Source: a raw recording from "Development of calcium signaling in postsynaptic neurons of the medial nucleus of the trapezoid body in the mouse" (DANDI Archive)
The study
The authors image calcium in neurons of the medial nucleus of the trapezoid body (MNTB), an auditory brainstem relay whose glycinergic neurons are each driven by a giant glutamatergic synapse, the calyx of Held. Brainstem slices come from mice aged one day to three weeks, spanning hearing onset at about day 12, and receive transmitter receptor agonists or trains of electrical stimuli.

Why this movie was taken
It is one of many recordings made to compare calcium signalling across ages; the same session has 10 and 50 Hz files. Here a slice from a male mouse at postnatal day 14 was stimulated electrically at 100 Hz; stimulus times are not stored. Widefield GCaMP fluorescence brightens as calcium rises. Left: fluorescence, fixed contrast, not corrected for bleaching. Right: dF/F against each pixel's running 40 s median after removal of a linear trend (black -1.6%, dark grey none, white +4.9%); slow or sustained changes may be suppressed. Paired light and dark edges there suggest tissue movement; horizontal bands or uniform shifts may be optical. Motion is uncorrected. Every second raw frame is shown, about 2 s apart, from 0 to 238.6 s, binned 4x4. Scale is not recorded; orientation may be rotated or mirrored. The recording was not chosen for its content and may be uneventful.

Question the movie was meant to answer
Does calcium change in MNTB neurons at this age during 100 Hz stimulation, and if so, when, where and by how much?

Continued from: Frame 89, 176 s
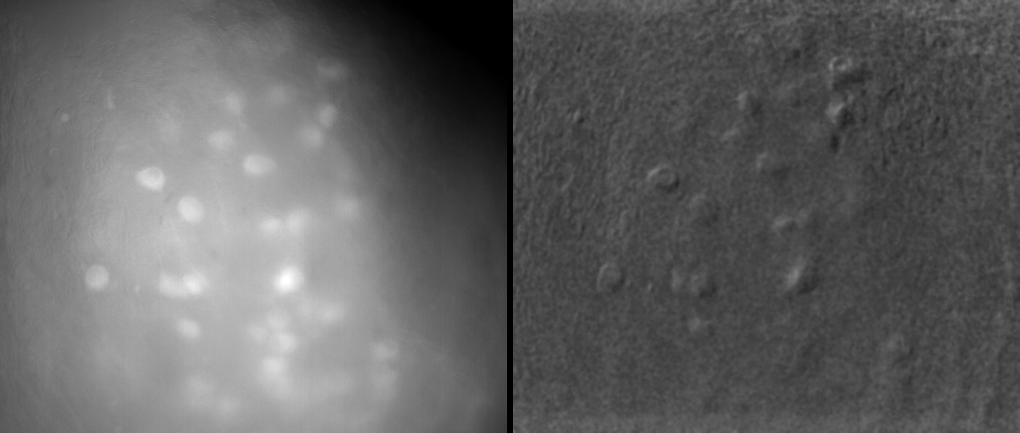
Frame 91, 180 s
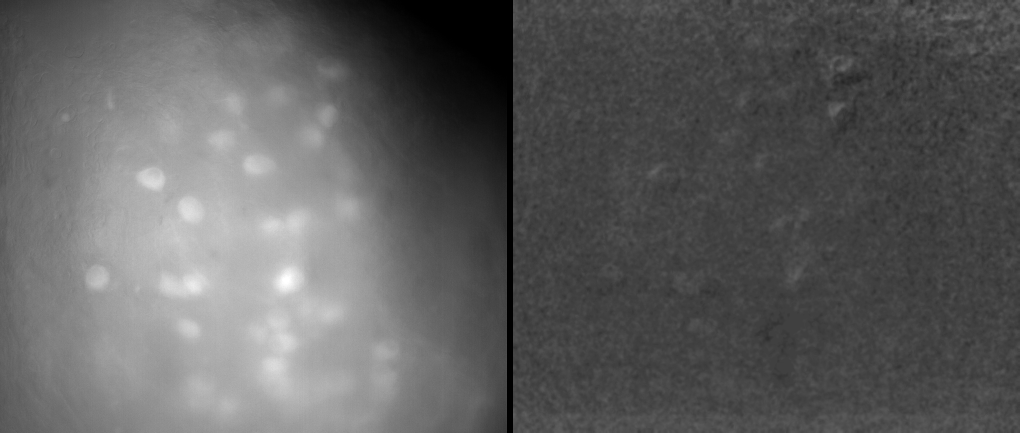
The MNTB neurons show no abrupt calcium rise as the movement edges fade, but the local group below the brightest soma keeps climbing slowly. The three brightening neurons gain about 0.1 to 0.3% more in raw fluorescence over these 4 s, too gradually to stand out in dF/F.

By 178 s the paired edges on visible somata in the middle of the group have mostly gone, including the dark half of the brightest one. Only part of this is the tissue moving back: about three quarters of the displacement remains at 180 s, so the slice has largely stayed in its new position and the running baseline now reflects it. Two somata near the upper edge still carry light and dark flanks, so that region has probably deformed differently. The brightest soma keeps a narrow slanted strip, and the bright pair keeps faint patches, all weaker than at 176 s. These patches shrink together with the movement edges and never fill the somata, so they are poor evidence for calcium. The darkening at 178 s crosses cell-free tissue and reverses by 180 s, so it is optical, and it could hide a brief response in the somata at both ends.

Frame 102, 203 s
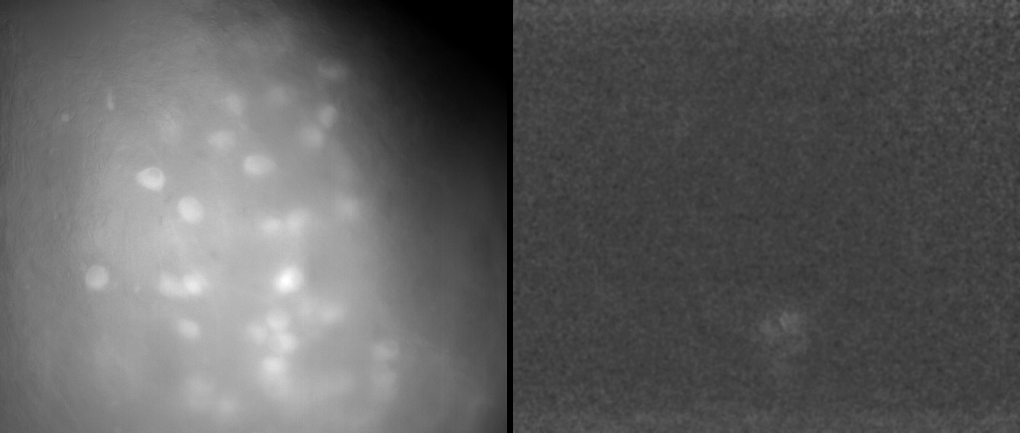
The cluster of four MNTB neurons below the brightest soma now rises clearly. Between 180 and 203 s each gains roughly 1 to 2% in raw fluorescence relative to its surroundings: the soma nearest the brightest one climbs fastest, by about 1% from 192 to 198 s and then levels off, while the others climb more gradually. In dF/F only the fast part shows, as patches of up to about 1% at 198 s that fill the cell bodies without dark partners. The brightest soma beside them does not rise.

The somata gain light without a dark ring around them, and the four start at different times, so calcium rising cell by cell is a reasonable reading; gradual refocusing of this patch of tissue remains possible. The patches look weaker at 203 s because the running median is catching up: the raw somata remain raised and visibly brighter. A lasting, staggered rise fits repeated firing, injury-related calcium loading or release from stores better than one train, which should lift and release the cells together.

The slice jolt at 186 to 188 s, which embossed cells and neuropil alike, had largely subsided by 198 s, so it does not readily explain the cluster.

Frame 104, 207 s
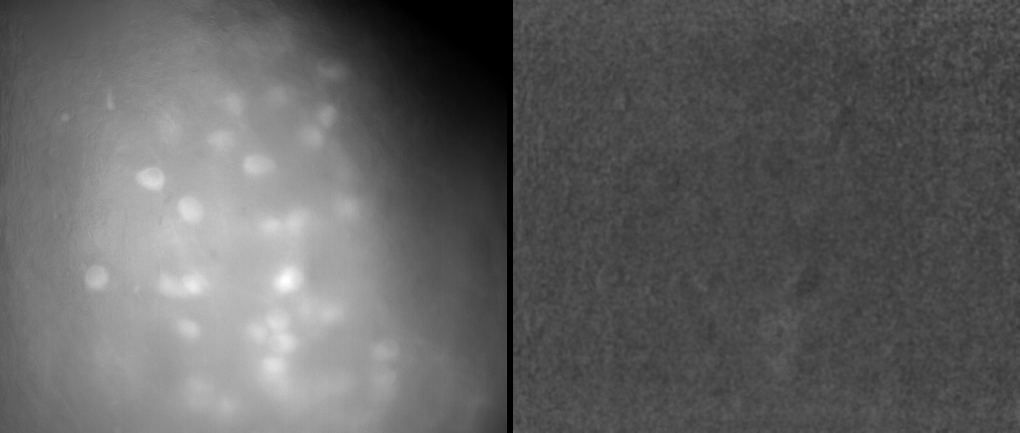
The raised cluster of MNTB neurons is not clearing its calcium, although it looks weaker in dF/F. By 207 s the somata that stood out at 203 s have lost their distinct outlines there, leaving a faint, diffuse glow. In raw fluorescence the same four cells hold their gains, and the soma at the edge of the cluster facing the bright pair is still brightening, by about 0.3% since 203 s. The apparent fade is therefore the running baseline catching up with a lasting elevation. Pumps and mitochondria should have lowered a brief evoked load within seconds, so calcium entry is continuing, clearance is impaired, or the optics have changed locally. Neighbouring labelled neurons do not join in, so any drive remains local.

At 207 s the brightest soma gains a slanted dark patch, and the bright pair and another well-labelled soma show faint edges, so the slice is shifting slightly again. The deep darkening at 205 s spans cell-free tissue, so it is optical, and it hides most of the cluster at that moment.

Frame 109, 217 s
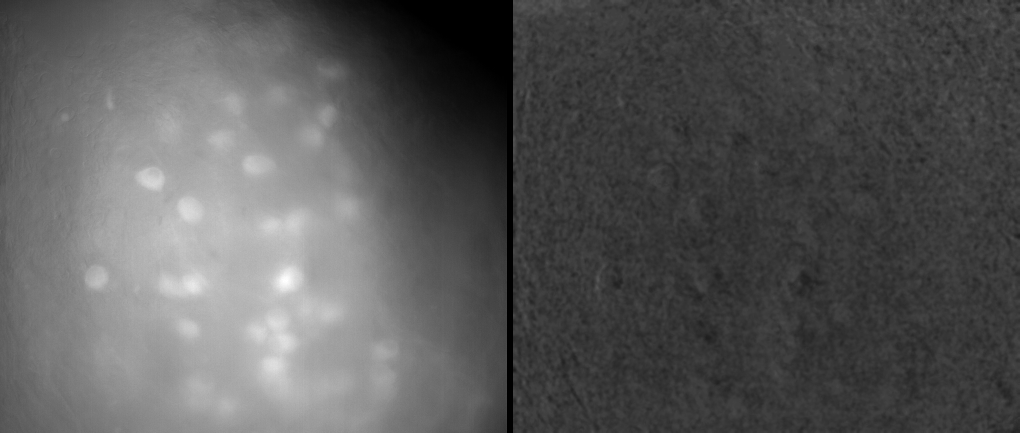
The cluster of MNTB neurons stays raised. In dF/F a faint, diffuse glow remains over it at 209 s, can still be traced at 213 to 215 s and almost merges with the surrounding tissue by 217 s, but the raw somata hold about 3% above their level before 120 s, relative to their surroundings. The soma facing the bright pair gains another 0.7% and now matches the others. These cells have therefore become lastingly brighter one after another. If this is calcium, it is a maintained load rather than a transient, as in neurons that fire persistently or can no longer clear calcium; gradual refocusing remains possible. No other soma clearly joins in.

Tissue movement dominates the dF/F view at the end. At 213 to 215 s several separate somata gain dark crescents along the same lower flank, some with light edges opposite, including one within the cluster. By 217 s the outlying soma has swapped its light and dark sides, indicating that the slice has shifted in another direction. The wider darkening at 217 s crosses cells and neuropil alike, so it does not show calcium clearance.

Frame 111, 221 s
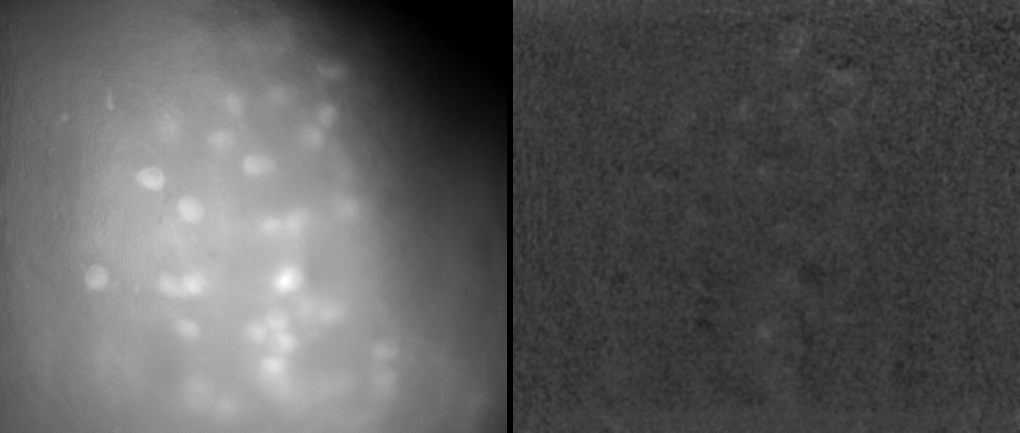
The MNTB neurons show no shared calcium rise; the slice makes another brief jolt. At 219 s at least five separate somata in the middle of the group, including the brightest one, gain a dark upper flank and a light lower flank. This is the reverse of the pattern at 176 s, so the tissue has moved roughly the opposite way. Calcium entry would not give separate cells the same two-sided pattern. By 221 s most of these edges are gone, although a soma near the upper edge shows a similar pair, and weak dark patches remain on the brightest soma and the one below the bright pair.

The cluster that rose near 198 s is still raised in raw fluorescence. The faint light patch on one of its somata at 221 s belongs to the cell that has been climbing latest, which gains about 0.3% since 217 s, so its slow rise is continuing rather than being renewed. The severe darkening at 219 s crosses cell-free tissue, so it is optical, and it hides the cluster at that moment.

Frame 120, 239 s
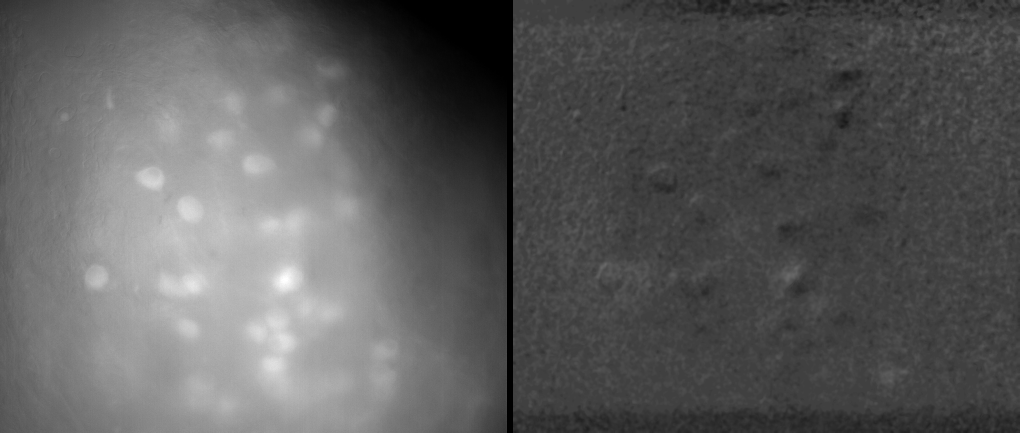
A new patch of tissue beside the MNTB somata brightens abruptly and stays bright, the sharpest local rise of the movie. It is faint at 223 s, clear at 225 s and peaks at 227 s at about 1.8% dF/F. Its apparent fade by 235 to 237 s is the running baseline catching up, because raw fluorescence there remains about 1.5% above its earlier level to the end. It has no dark partner and the tissue moves little while it rises, so displacement does not explain it.

The source is uncertain. The patch is about one and a half times as wide as a soma and lies below the bright pair, beside the soma beneath it, without filling either; those cells do not rise. It could be an out-of-focus neuron with dendrites, or glia if they express GCaMP. A rise within about 4 s that is then held fits a lasting calcium load better than one burst cleared by pumps. The earlier cluster also stays raised, its latest member gaining slightly more, but other neurons do not join.

Slice movement returns at 233 s and splits several somata into light and dark flanks at 239 s. The recording ends with local, sustained elevations but no second shared response.

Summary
MNTB principal neurons are glycinergic relay cells, each normally driven by one calyx of Held. Spikes and glutamate receptors admit calcium, which buffers, pumps and mitochondria then clear. AMPA currents become faster and NMDA receptor currents smaller as this synapse matures [PMC9200272], which may limit calcium entry per impulse at P14.

About two dozen labelled somata stay visible throughout. Raw fluorescence shows changes that the running median hides. Most somata brighten at some time by roughly 1 to 5% relative to their surroundings, slowly and one after another. Between 118 and 124 s the labelled area rises by 2 to 2.4% and tissue outside it by about 1%; afterwards the nucleus stays about 1.4% brighter than its surroundings to the end. Four somata below the brightest one gain about 3% from 140 to 220 s and stay raised, as does a patch that steps up by about 1.5% at 223 to 227 s. The shared brightening at 54 to 60 s and the jolts at 88, 172 to 176 and 219 s are tissue movement.

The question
Probably yes, but weakly. Stimulus times are missing, yet 120 to 124 s is the likeliest stimulation period: another P14 slice stimulated at 100 Hz shows a similar field-wide lift of about 6 s with rises of 1 to 4% in at least a dozen somata, decaying within about 2 to 10 s. Here only one soma, at the lower edge, shows a comparable brief rise, about 1% at 124 s and gone by 126 s. The rest is a diffuse lift of the nucleus, partly optical, and a lasting step. The slow rises before and after this time are not locked to it. Weak recruitment, strong calcium handling and poor detection remain indistinguishable, and no age effect follows.

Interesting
First, the nucleus steps up within about 4 s and does not return. This could be calcium held up in neurons and neuropil, but a field margin dims by about 3% at the same moment, so an optical or mechanical change is possible. Confidence is moderate to low. Time-stamped stimulation with a calcium-insensitive marker would separate these.

Second, neurons brighten in sequence and stay bright, most clearly the cluster of four. Calcium loading in stressed or persistently firing cells would fit, and the somata gain light without losing it around them, but slow refocusing is not excluded. Cell-attached recording, repeated focal stacks and trials without stimulation would test this.

Third, the patch at 223 to 227 s is broader than a soma and spares the labelled cells around it. It could be dendrites, an out-of-focus neuron or GCaMP-expressing glia. Confocal imaging with an astrocyte marker, plus tetrodotoxin and glutamate receptor blockers, would help.

